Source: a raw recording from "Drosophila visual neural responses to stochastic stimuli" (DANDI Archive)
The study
The authors image neurons of the motion-detection circuit in the optic lobe of living Drosophila during visual stimulation. They alter ion channel expression in single cell types to ask how the timing of inputs to the direction-selective T4 and T5 cells relates to speed tuning. Mi1 neurons are excitatory medulla inputs to T4.

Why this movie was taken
It is one of many recordings of Mi1 activity; others come from flies with the potassium channel slowpoke knocked down or overexpressed in Mi1. This is a female control fly with no manipulation listed. Mi1 neurons carry GCaMP6f (brighter when calcium rises), imaged by two-photon microscopy at 930 nm. There is one greyscale panel. The 59.69 s excerpt has 195 frames, each averaging 4 raw frames (about 0.31 s apart, assuming the stated 13 Hz; a series header says 3 Hz, taken to be an error), so faster changes are blurred. The scale and the stimulus shown are not recorded. Stored frames appear already motion-corrected, so black margins and jumps may occur; stripes or uniform flicker are probably stray stimulus light. Contrast is fixed, with light smoothing; bleaching is uncorrected. The clip was not chosen for its content and may be uneventful.

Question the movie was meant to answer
Does calcium in the Mi1 neurons of a control fly change over time during a visual-stimulus session, and if so where and how fast?

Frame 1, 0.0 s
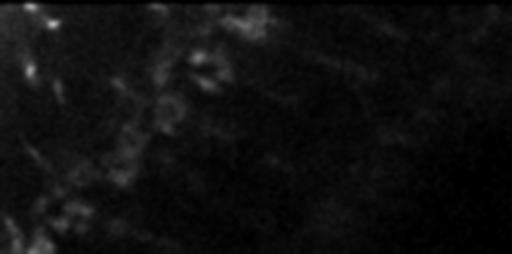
Mi1 neurons repeat once per column across the fly's medulla, each sending a neurite through the layers with arbors near M1, M5 and M9-10. In known work, light hyperpolarises L1, whose glutamate otherwise inhibits Mi1. Brightening relieves that inhibition, with other glutamatergic and GABAergic pathways also contributing [PMC6845231], so Mi1 depolarises, calcium enters and its terminals release acetylcholine onto T4 dendrites in M10. The time course of this ON signal, set partly by Mi1's own ion channels, is one of the delays T4 compares across neighbouring columns to extract motion direction. This control fly provides the unmanipulated reference for the slowpoke experiments.

At the start, the Mi1 arbors hold modest, uneven GCaMP6f signal. A diagonal chain of ring- and horseshoe-shaped arbors probably marks one medulla layer, each cluster perhaps belonging to one column, while thin neurites and compact bright spots flank it. The layer cannot be identified from this plane alone. The brightest spots and the horseshoe arbor could contain more calcium, but denser membrane, more indicator or better focus would look the same. The faint processes on the far side of the chain may be thinner, partly out of plane or less well lit. One frame sets a baseline; only later changes can reveal activity.

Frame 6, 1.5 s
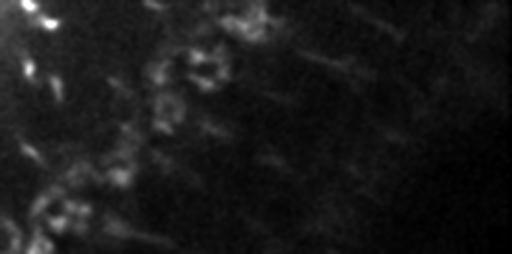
Calcium is probably rising in many Mi1 neurons at once. The chain of arbors changes little over the first half second, then its GCaMP6f signal climbs from about 0.9 s and is still rising at 1.5 s. The lowest cluster roughly doubles, the mid-chain nearly does, and the ring gains about 1.4-fold. The compact profiles on the near side join in. Several columns rising together would fit a shared input, such as brightening over a wide visual area that releases Mi1 from L1's glutamatergic inhibition, but the stimulus is unknown.

The climb takes most of a second, slower than GCaMP6f's known rise, so it may reflect sustained drive or calcium accumulating in the processes. The haze between near-side processes also gains about 1.6-fold. That could be out-of-focus Mi1 fluorescence, or a change in how brightly the whole area is seen. Only the larger gains are good evidence for calcium in particular arbors. The ring keeps nearly the same outline, so focus moved little there.

The far neurites start earlier, doubling by 1.2 s, and the haze and dark gaps around them brighten with them. A change in illumination or light collection there is at least as likely as calcium. A later decline with arbor shapes unchanged would strengthen the calcium reading in the chain.

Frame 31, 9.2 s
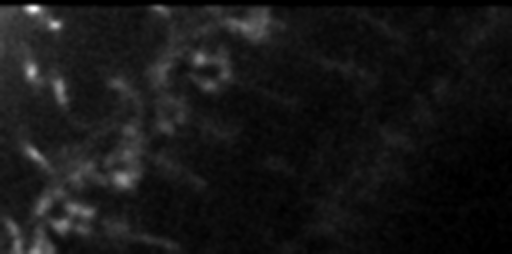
Calcium in the Mi1 arbors probably rises and falls repeatedly, with neighbouring columns only partly in step. The signal falls by 2.8 s, as expected if calcium is pumped out once drive drops. The ring-shaped arbor is bright again at 3.4 s while the mid-chain cluster beside it barely changes. The mid-chain and lowest clusters then surge, close to doubling by 4.9 to 5.2 s, with the ring sharing the peak at 4.9 s. The ring sinks to a low near 6.2 s and the mid-chain near 7.4 s. Much of the chain brightens by 8.0 s, when the upper arbor reaches about four times its level at 5.8 s, and the ring and upper arbor fade by 8.9 s.

The ring keeps its outline through these swings, which supports calcium over focus there and meets the test set earlier. Since each Mi1 views its own point in space, a patterned or flickering stimulus could drive columns at different times, with shared brightening driving them together, but the stimulus remains unknown.

The far neurites follow another course. They fade to about a third from 3.4 to 4.9 s and begin to return only at 9.2 s. They stay in place and the haze between them dims with them, so shading of that side is likelier than lost focus or calcium in each process. The upper arbor's surge came while that side was dim, which supports calcium there.

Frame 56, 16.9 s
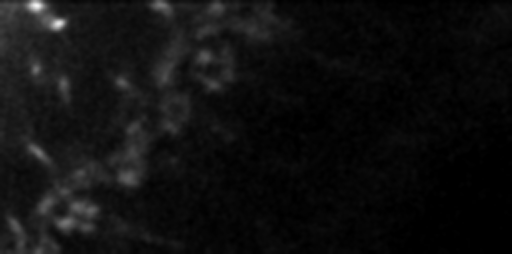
The Mi1 columns keep cycling their calcium, and the chain's lower clusters show it best. After a shared peak near 9.5 to 9.8 s, their GCaMP6f signal sinks to a low at 11.7 to 12.0 s and partly recovers by 12.9 s. The mid-chain peaks at 13.5 s, sinks again at 14.5 s, roughly doubles by 15.4 s and is fading by 16.9 s. The cluster outlines survive each dip, so repeated bouts of depolarisation and calcium clearance are the likelier cause, perhaps as light changes in each column's part of the visual field.

The ring-shaped arbor shares the 14.5 s dip and more than doubles in the rebound, but changes little at 11.7 s, again suggesting only partial synchrony.

The far neurites and the arbor at the chain's upper end behave differently. They are clear from 11.7 to 12.9 s, fade from about 13.5 s, about 10 s after the earlier fade, and do not recover when the lower clusters brighten. Under the low signal the far neurites remain in the same places, and the haze and dark gaps around them darken in proportion. That is not what loss of the focal plane should do. The light path to that side is probably being shaded, with the upper arbor partly inside the affected area, though lower calcium cannot be excluded.

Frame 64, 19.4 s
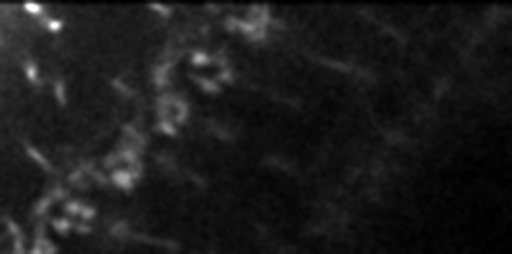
The Mi1 chain probably goes through a gradual calcium rise while the far side separately regains its brightness. The mid-chain cluster is low at 16.6 to 17.2 s, climbs from 17.8 s and about doubles by 18.8 s. The lowest cluster starts more slowly but peaks at the same time, and the ring gains more gently. Both lower clusters rise ahead of most far processes, so depolarisation and calcium entry explain them better than whatever restores the far side.

The upper arbor and far neurites strengthen from 17.8 s, fastest from 18.8 to 19.1 s. A faint, hazy band appears beyond them, roughly parallel to the chain. The darkest tissue between and beyond them brightens too, about 10 s after their previous return, so illumination or light collection on that side has probably recovered.

The ring arbor's brightest spot stands out again, making it look more like a horseshoe, and its neighbour sharpens into a small ring. A small focus change may contribute, but both outlines were also weaker when the signal was low.

The neurites run from the chain toward the hazy band, so the band is possibly a second Mi1 arbor layer, joined to the first by each column's neurite. Which layers these are remains unknown.

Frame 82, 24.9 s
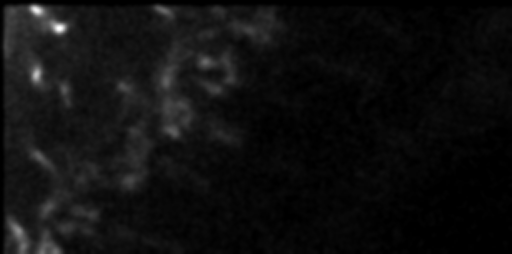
The mid-chain Mi1 cluster probably goes through two more calcium rises. Its GCaMP6f signal dips at 20.0 to 20.6 s, peaks at 21.2 s, dips at 22.5 s and peaks again at 23.1 s before falling. The small loop within it is clear at both peaks, so calcium entering during depolarisation and then being cleared explains this better than steady drift. The ring arbor and small ring join both peaks and keep their outlines. Their second peak comes one frame earlier, at 22.8 s.

The upper arbor is out of step: it is brightest at 20.6 s, while the mid-chain is dim, but weaker at 23.1 s. That fits columns receiving differently timed input, but the upper arbor also lies partly within the area where brightness slowly changes.

The far neurites and the possible second arbor layer fade sharply at 23.7 s, again about 10 s after the previous fade, and are very faint by 24.9 s. The fade begins about a second before the tissue shifts sideways, and the neurites stay in place under the low signal. Recurrent shading of that side is therefore likelier than slipping focus. The chain dims as well, by more than half in the mid-chain, so falling calcium probably adds there.

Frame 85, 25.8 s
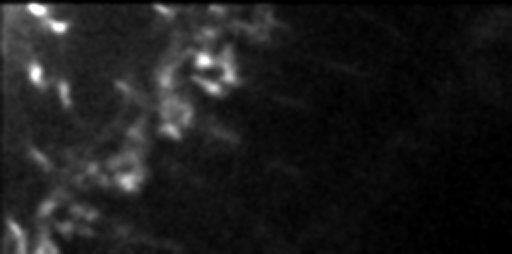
Calcium probably surges in many Mi1 columns at once, consistent with a shared depolarisation, though the visual trigger is unknown. After one more faint frame at 25.2 s, GCaMP6f signal climbs steeply through 25.5 and 25.8 s in the ring arbor, the small ring beside it and the chain below. From 24.9 s the ring gains about threefold, the mid-chain nearly threefold and the lowest cluster less than twofold.

The columns may not start together. The ring arbor and its neighbour are clearly brighter by 25.5 s, while the cluster further down the chain makes most of its gain by 25.8 s. That could reflect each column's own visual input, but one averaged frame is too short a lag to time confidently.

The ring arbor keeps nearly the same outline from dim to bright, so reduced calcium probably explains most of the preceding low there. The near-side profiles, haze and faint far neurites brighten too, mostly by 1.4- to 1.9-fold. Out-of-focus calcium signal from a shared surge could do this, as could a general gain in brightness. The much larger changes in the ring and mid-chain are therefore the best evidence for calcium.

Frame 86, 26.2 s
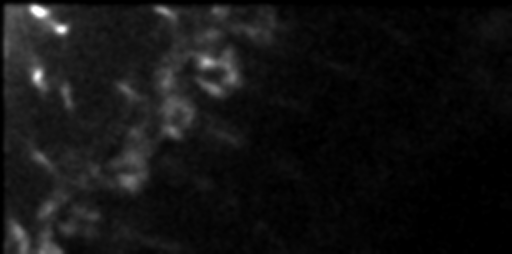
The shared Mi1 calcium surge is probably already ending, as drive drops and the arbors clear calcium by pumping it out and into stores. Within one averaged frame, GCaMP6f signal falls by nearly 40% in the ring arbor, the small ring beside it and the mid-chain cluster. The rise took about two frames, so these columns were probably driven by a brief input rather than a sustained one.

The ring arbor keeps its outline and the small ring stays recognisable, so lost focus is an unlikely main cause. The fall is not confined to the arbors, however. The thin neurite beside the chain and most near-side profiles lose a little over a quarter, as does the haze, and the far side loses more. Either calcium falls in all these processes together, with the haze following as their out-of-focus signal, or a general loss of brightness accompanies it. The arbors' extra loss is the part most securely due to calcium.

The drop is quick for GCaMP6f, whose decay usually takes a few hundred milliseconds, which also hints that something besides clearance steepens it. The tissue shifts slightly and the mid-chain loop blurs.

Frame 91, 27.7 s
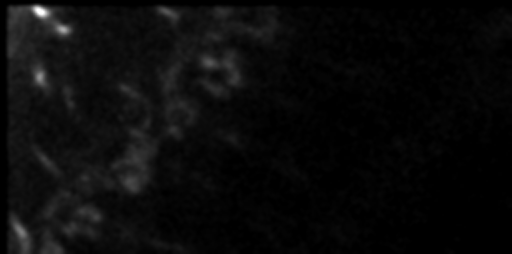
Many Mi1 columns probably go through another brief calcium rise and fall, though tissue movement now looks like a larger contributor. GCaMP6f signal reaches a low at 26.5 s, climbs over the next two frames to a peak at 27.1 s, then falls to a deeper low by 27.7 s. The ring arbor makes most of its gain by 26.8 s, whereas the mid-chain cluster jumps mainly by 27.1 s and stays fairly bright at 27.4 s while the small ring fades. The ring leading the mid-chain cluster repeats the order of the 25.8 s surge, making a real timing difference between columns more plausible, such as a stimulus reaching them in sequence.

Against a purely neural cycle, both lows coincide with tissue shifts. The last step is the clearest case: as the tissue reaches one of its largest displacements so far, the ring, mid-chain and haze all lose over 40% in a single frame, and the lowest cluster and near-side profiles also dim. A faint loop emerges beside the chain, so the plane has probably changed slightly too. Lows at about 25.2, 26.5 and 27.7 s could reflect rhythmic input or rhythmic brain movement.

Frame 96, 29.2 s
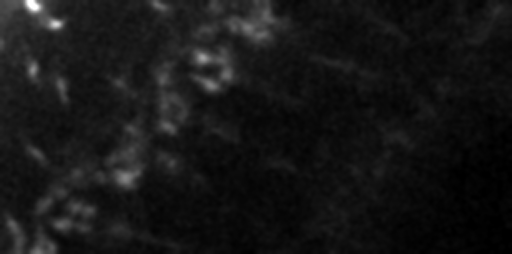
The Mi1 columns probably begin another shared calcium rise, after the tissue has returned from its displaced position. The low continues to 28.0 s. By 28.3 s the tissue shifts back, the upper arbor brightens and the faint loop beside the chain is lost, while the ring and mid-chain gain little. This first recovery is probably mostly a return of position.

A clearer calcium candidate follows. Between 28.6 and 28.9 s the ring arbor, small ring and mid-chain cluster brighten about 1.5-fold with little sideways movement. The ring keeps its outline, as expected if shared input depolarises these cells. The haze rises almost as much, so part of the gain may be general brightness or out-of-focus Mi1 signal. Far neurites and the possible second layer return by 29.2 s, together with the dark tissue around them and about 10 s after their last return. That fits the recurrent brightening of that side rather than refocusing.

The ring levels off by 28.9 s while the mid-chain keeps gaining, in keeping with the earlier ring-first order. The mid-chain's weak bump at 28.3 s, dip and later rise also make a regular rhythm of about 1.3 s less convincing.

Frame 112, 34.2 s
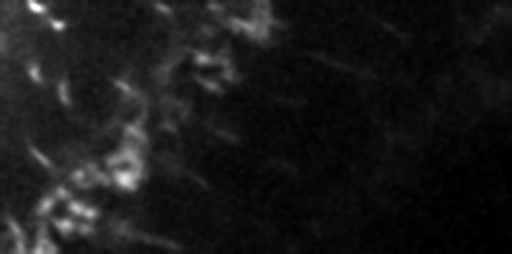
Calcium probably rises strongly in the lower Mi1 columns while it levels off or falls in the ring arbor, so the columns now look out of step. The rise starting at 28.9 s lasted to about 30.5 s in the lower columns, and all arbors were dimmer by 30.8 to 31.1 s. A brief shared rise at 31.7 s was largely over by 32.0 s. The ring is bright again from 32.6 to 33.2 s. The mid-chain and lowest clusters instead make their largest gain between 33.2 and 34.2 s, by about half, as the ring loses nearly a third and the small ring fades.

The lowest cluster keeps its pattern of spots while brightening, and haze farther from the chain does not rise. Opposite changes in neighbouring arbors cannot come from a general gain in brightness, so this is the clearest sign yet of calcium entering particular columns. Each column receiving light changes at its own time could explain the offset, but this lag is much longer than the earlier ring-first lags.

The far neurites and possible second layer fade from 33.5 to 34.2 s, again about 10 s after their last fade, and the upper arbor dims with them. This recurrent dimming can weaken the upper chain, including some of the ring's loss, but it barely reaches the lower clusters and cannot explain their gain.

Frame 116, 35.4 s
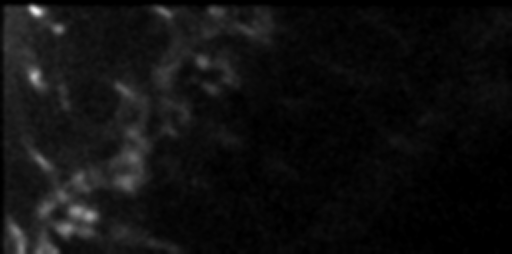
The Mi1 columns probably reach a shared calcium peak and then clear it, with the lowest cluster holding its signal longest. The mid-chain and lowest clusters peak together at 34.5 to 34.8 s, their brightest so far, while the small ring returns and the ring arbor recovers to 34.8 s. The ring and mid-chain then fall to just over 40% by 35.4 s. The lowest cluster falls to a little over half in two similar steps, as if its drive ended later or its calcium cleared more slowly. The overlapping peaks make the columns look less out of step than they did at 34.2 s.

The ring and mid-chain keep recognisable outlines at 35.1 s, which supports falling calcium. Haze and every near-side profile dim as well, the haze by almost half, so a general loss of brightness or a small displacement probably adds. Beyond that shared loss, the ring and mid-chain fall further, whereas the lowest cluster only matches the haze. The slower hold therefore rests on comparing columns rather than on absolute signal.

The upper arbor and far neurites already dim while the lower chain is near its peak, continuing the recurrent dimming of that side.

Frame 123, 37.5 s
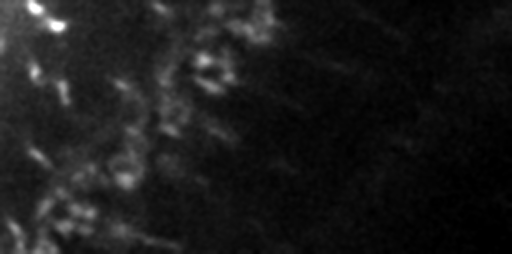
Calcium in the Mi1 chain probably clears to a low and then surges again, most strongly in the ring and upper arbors. GCaMP6f signal in the ring sinks until 36.3 s and climbs steeply from 36.9 to 37.5 s, more than doubling. The ring keeps its outline as it goes from faint to one of the brightest arbors, which fits renewed depolarisation and calcium entry. The lowest cluster behaves differently on the way down. It holds most of its signal to 36.0 s while the others are already low, then dips to 36.9 s and rejoins the surge with a gain of about half, ending as bright as the ring.

The mid-chain makes most of its gain by 37.2 s while the ring is still rising at 37.5 s, which weakens the idea of a fixed ring-first order.

The near-side haze and profiles also gain roughly 1.4- to 1.7-fold, so the lower clusters barely exceed the general rise, and only the ring and upper arbor clearly do. The far side brightens briefly as well. Shared calcium with out-of-focus signal, or a general gain in brightness, could explain that common part.

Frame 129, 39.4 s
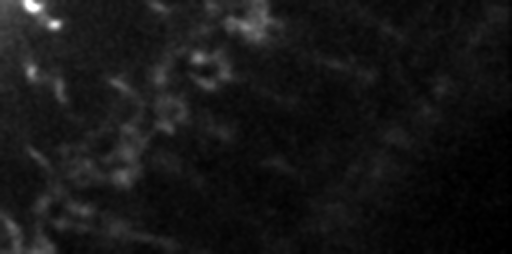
The shared Mi1 calcium surge probably ends here, with the arbors clearing calcium after their drive drops. The chain is near its peak from 37.5 to 37.8 s, and the ring, mid-chain and lowest clusters then fall together by 38.2 s. All keep recognisable outlines, which favours calcium. Haze falls too, but by less than the ring, so only part of the drop is shared by the whole area.

A weak recovery follows at 38.8 to 39.1 s, clearest in the upper arbor and modest in the ring. This could be a smaller calcium rise, but the far neurites and the dark tissue around them brighten at the same time, about 10 s after their last return. The upper arbor's gain is therefore probably largely the recurrent brightening of that side.

At 39.4 s the ring, mid-chain, lowest cluster and several near-side profiles all dim together while the far side stays bright, so calcium may be falling in the chain or brightness may be dropping locally. The far band now shows separate faint patches, supporting a second layer of column-by-column arbors.

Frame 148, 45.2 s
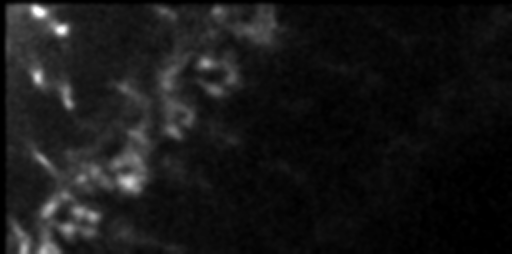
Calcium probably rises and clears more than once in the Mi1 chain, then surges through the lower columns. GCaMP6f signal in the ring is high from 39.7 to 40.3 s, dips with the rest of the chain at 40.6 s, and rises again to a shared peak at 41.8 to 42.2 s before sinking by 43.4 s. The far neurites and upper arbor stay clear during that last fall, so a general loss of brightness explains it poorly and falling drive with calcium clearance fits better. The lowest cluster instead becomes brighter from 42.5 to 43.7 s, probably through separately timed input.

At 44.0 s the far neurites and second band fade again, about 10 s after the previous fade, and the upper arbor follows. As before, the dark tissue around them dims in proportion. The ring falls through 44.9 s, probably partly from that shading.

The ring then doubles, the mid-chain gains about 1.6-fold and the lowest cluster about 1.3-fold by 45.2 s while the far side stays dim. The tissue is displaced but moves little more in this step, and the mid-chain loop is already recognisable, so a shared depolarisation is likely. Haze and near-side profiles gain somewhat less, leaving room for a general contribution.

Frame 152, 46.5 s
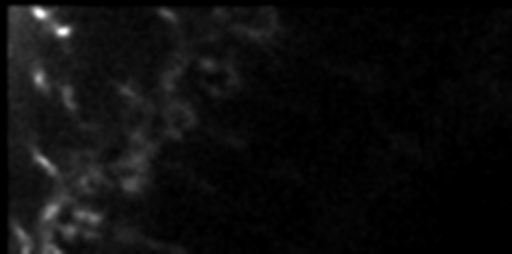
The Mi1 surge probably holds for several tenths of a second and then ends, with columns clearing calcium at different times. The mid-chain cluster's GCaMP6f signal stays high from 45.2 to 45.8 s, so its drive probably outlasts that of the brief 25.8 s surge. The ring arbor already fades by 45.8 s and continues down, whereas the mid-chain declines modestly by 46.2 s and halves by 46.5 s, to about 40% of its peak. The lowest cluster keeps about 60%, repeating its late hold at 35.4 s. Input ending later there, or slower clearance, could explain both.

The ring and lowest cluster keep recognisable outlines, and the far side was already dim before the decline, so its recurrent fade does not explain the fall. The haze and near-side profiles nevertheless dim too. The diagonal near-side neurite loses more than a quarter and the haze over 40%, so a general loss of brightness, or the large displacement reached here, probably steepens the drop. The ring and mid-chain fall further than the haze, and the ring starts while the rest of the chain is still rising. Those differences are the best evidence for calcium clearing column by column.

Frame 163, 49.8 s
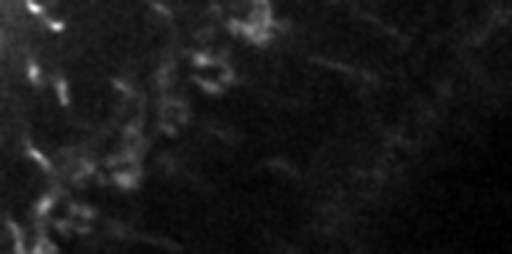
The Mi1 columns probably go through one complete calcium rise and fall, then start another as the far side brightens again. GCaMP6f signal climbs from 46.5 s to 47.7 s in the ring arbor, small ring and lowest cluster. The ring more than doubles while haze gains about 1.5-fold. The ring stays bright at 48.0 s as the small ring fades, and by 48.6 s the chain has dimmed. Its arbors keep their outlines, which fits a shared depolarisation followed by calcium clearance.

From 48.6 s the far neurites and second band return while the lower chain stays dim. The dark tissue between them brightens too, about 10 s after their last return, so this is the recurrent brightening of that side rather than tilt. The upper arbor, ring and mid-chain then brighten clearly from 49.2 to 49.8 s, by more than the haze around them, so renewed calcium entry is likely in addition.

The lowest cluster gains only about as much as the haze this time, and mainly in its lobe nearest the diagonal neurite, while its other spots stay dim. Input may differ even between processes within one cluster, or the plane may have shifted slightly there. The far side's cycle hardly affects this cluster, so it does not explain when the cluster responds strongly.

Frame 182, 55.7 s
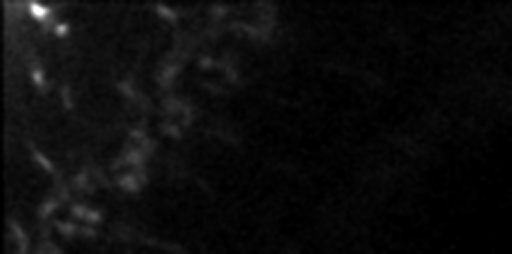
The Mi1 columns probably go through three more calcium rises and then clear calcium across the chain. The first is shared and sharp: by 50.2 s the ring arbor and mid-chain cluster gain more than 1.6-fold within one frame, well above the haze, and then decline at different rates. The mid-chain peaks again at 51.7 s, as the upper arbor fades. The ring drops by 52.9 s while the mid-chain makes a smaller peak, with outlines kept and a far neurite still visible, favouring differently timed input over a general change in brightness.

The third rise is shared. From 53.5 to 54.2 s the ring, small ring, mid-chain and lowest clusters all nearly double, while the far side stays level or fades slightly. The lowest cluster then holds its signal to 55.1 s as the ring and small ring drop at 54.5 s, again suggesting later input or slower clearance there.

The far neurites fade from about 53 to 54.5 s, about 10 s after their last fade, and the tissue shifts.

By 55.7 s all the arbors are dim but recognisable, consistent with lower calcium. The near-side profiles and haze dim too, so a general loss of brightness probably contributes.

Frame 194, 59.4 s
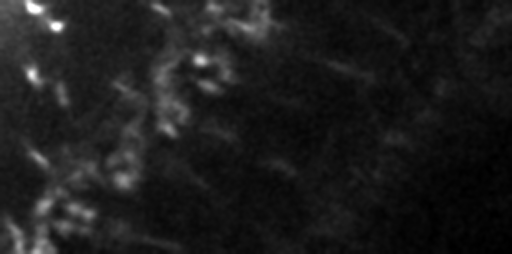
The Mi1 columns probably go through a brief shared calcium rise, a longer one that the mid-chain largely misses, and then another shared rise as the clip nears its end. GCaMP6f signal in the ring arbor, small ring and mid-chain cluster is up at 56.3 s and down at 56.9 s, with outlines kept. By 57.5 s the ring and upper arbor brighten again and stay fairly bright to 58.8 s, and the lowest cluster also rises and holds, while the mid-chain between them stays dim. An intermediate arbor left behind is hard to explain by a graded change in brightness along the chain, so separately timed input is likely.

By 59.4 s the ring, small ring, mid-chain and lowest cluster are all brighter, the mid-chain by about 1.6-fold in one frame against about 1.2-fold for the haze. Shared depolarisation is therefore likely. The far neurites and second band return at the same time, about 10 s after their last return, and may add to the upper chain but hardly to the lower.

Overall, calcium probably changes repeatedly over roughly a second, most convincingly where neighbouring arbors differ. The far side's regular 10 s cycle is a separate process. Without the stimulus record or a calcium-insensitive marker, the visual cause and true speed remain unresolved.

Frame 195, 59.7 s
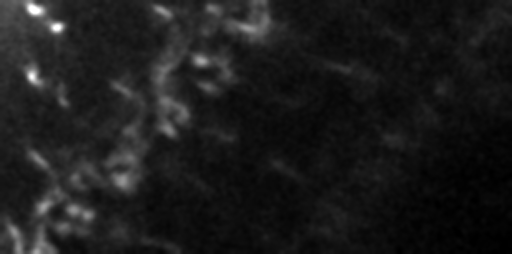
The Mi1 columns probably hold most of the calcium gained in the last shared rise, and the clip ends before any clear clearance. GCaMP6f signal slips modestly in the ring arbor, mainly in its two brightest spots, while the small ring, mid-chain and lowest clusters stay fairly bright. The ring keeps its outline, so its depolarising drive could be starting to drop, but one averaged frame cannot separate a decline from ordinary fluctuation.

The plane has probably moved slightly as well. The small ring and the mid-chain loop open into clearer outlines without brightening much, and one near-side profile thins and dims while its neighbours persist. Calcium alone would not be expected to reshape arbors in this way within about 0.3 s, so focus may account for much of the ring's change. The far neurites remain, with one now traceable a little further, which argues against general focus loss.

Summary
Mi1 neurons repeat in each column of the fly medulla and carry ON signals to T4. In known work, light hyperpolarises L1 and so relieves its glutamatergic inhibition of Mi1, with other pathways contributing [PMC6845231]; Mi1 depolarises and calcium enters. Here GCaMP6f signal rose and fell about 20 times in each main arbor of a chain that is probably one medulla layer. Many columns rose together, for example by 4.9, 8.0, 25.8, 50.2 and 54.2 s; the 25.8 s surge was already fading at 26.2 s. Others were out of step: the lower columns gained strongly by 34.2 s as the ring arbor weakened, and at 45.2-46.5 s the ring faded before the lower columns. A separate, slower process affected the far neurites and the possible second arbor layer. They dimmed three- to fourfold and recovered every 10.0 s, about 5 s bright and 5 s dim, without losing their pattern.

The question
Partly. Calcium probably changes repeatedly in the chain's arbors at irregular intervals, with rises over about 0.3-1 s and falls within about 0.3-1 s. The best support is where neighbours differ: from 33.2 to 34.2 s the lower clusters gained about half while the ring lost nearly a third. At 24.9 and 45.2 s the tissue was similarly displaced and the far side dim, yet the mid-chain was nearly three times brighter at 45.2 s. About three quarters of the frame-to-frame variation is shared by arbors, near-side neurites and haze. That part could be common drive seen with its out-of-focus signal, or a general change in brightness. The far side's cycle is poor evidence for calcium or for lost focus: neurites, haze and dark gaps scaled together in place, and the effect graded smoothly across layers, touching the upper arbor and ring but hardly the lowest cluster. Averaging and GCaMP6f hide the true speed, and without the stimulus record or a calcium-insensitive marker, visual cause and exact size stay unresolved.

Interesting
1. The far side cycles every 10.0 s through all six cycles, and the tissue shifts sideways at the same period. Moving tissue or fluid may shade the light path; in other work, air sacs and tissue under the cuticle block imaging [PMC8846588]. Stimulus timing is another candidate, since other Mi1 recordings used 5 s full-field flashes [PMC6845231], perhaps acting through the fly's movement. High confidence in the period, low in the cause. The stimulus log and a red reference marker would decide.

2. The ring and small ring tend to lead the mid-chain and lowest clusters by less than one averaged frame, clearly at 25.5 and 26.8 s, though not at 37.2 s. A stimulus reaching columns in sequence, or slower calcium handling lower down, could do this. Moderate confidence in the tendency, low in the cause. Faster imaging aligned to a known stimulus would test it.

3. The lowest cluster changes more slowly and holds its signal after its neighbours dim (35.1, 46.5 and 54.8 s). Its input may end later, or it may clear calcium more slowly. Low to moderate confidence. Full-field flashes, with receptive fields mapped and a red reference marker, would separate these.

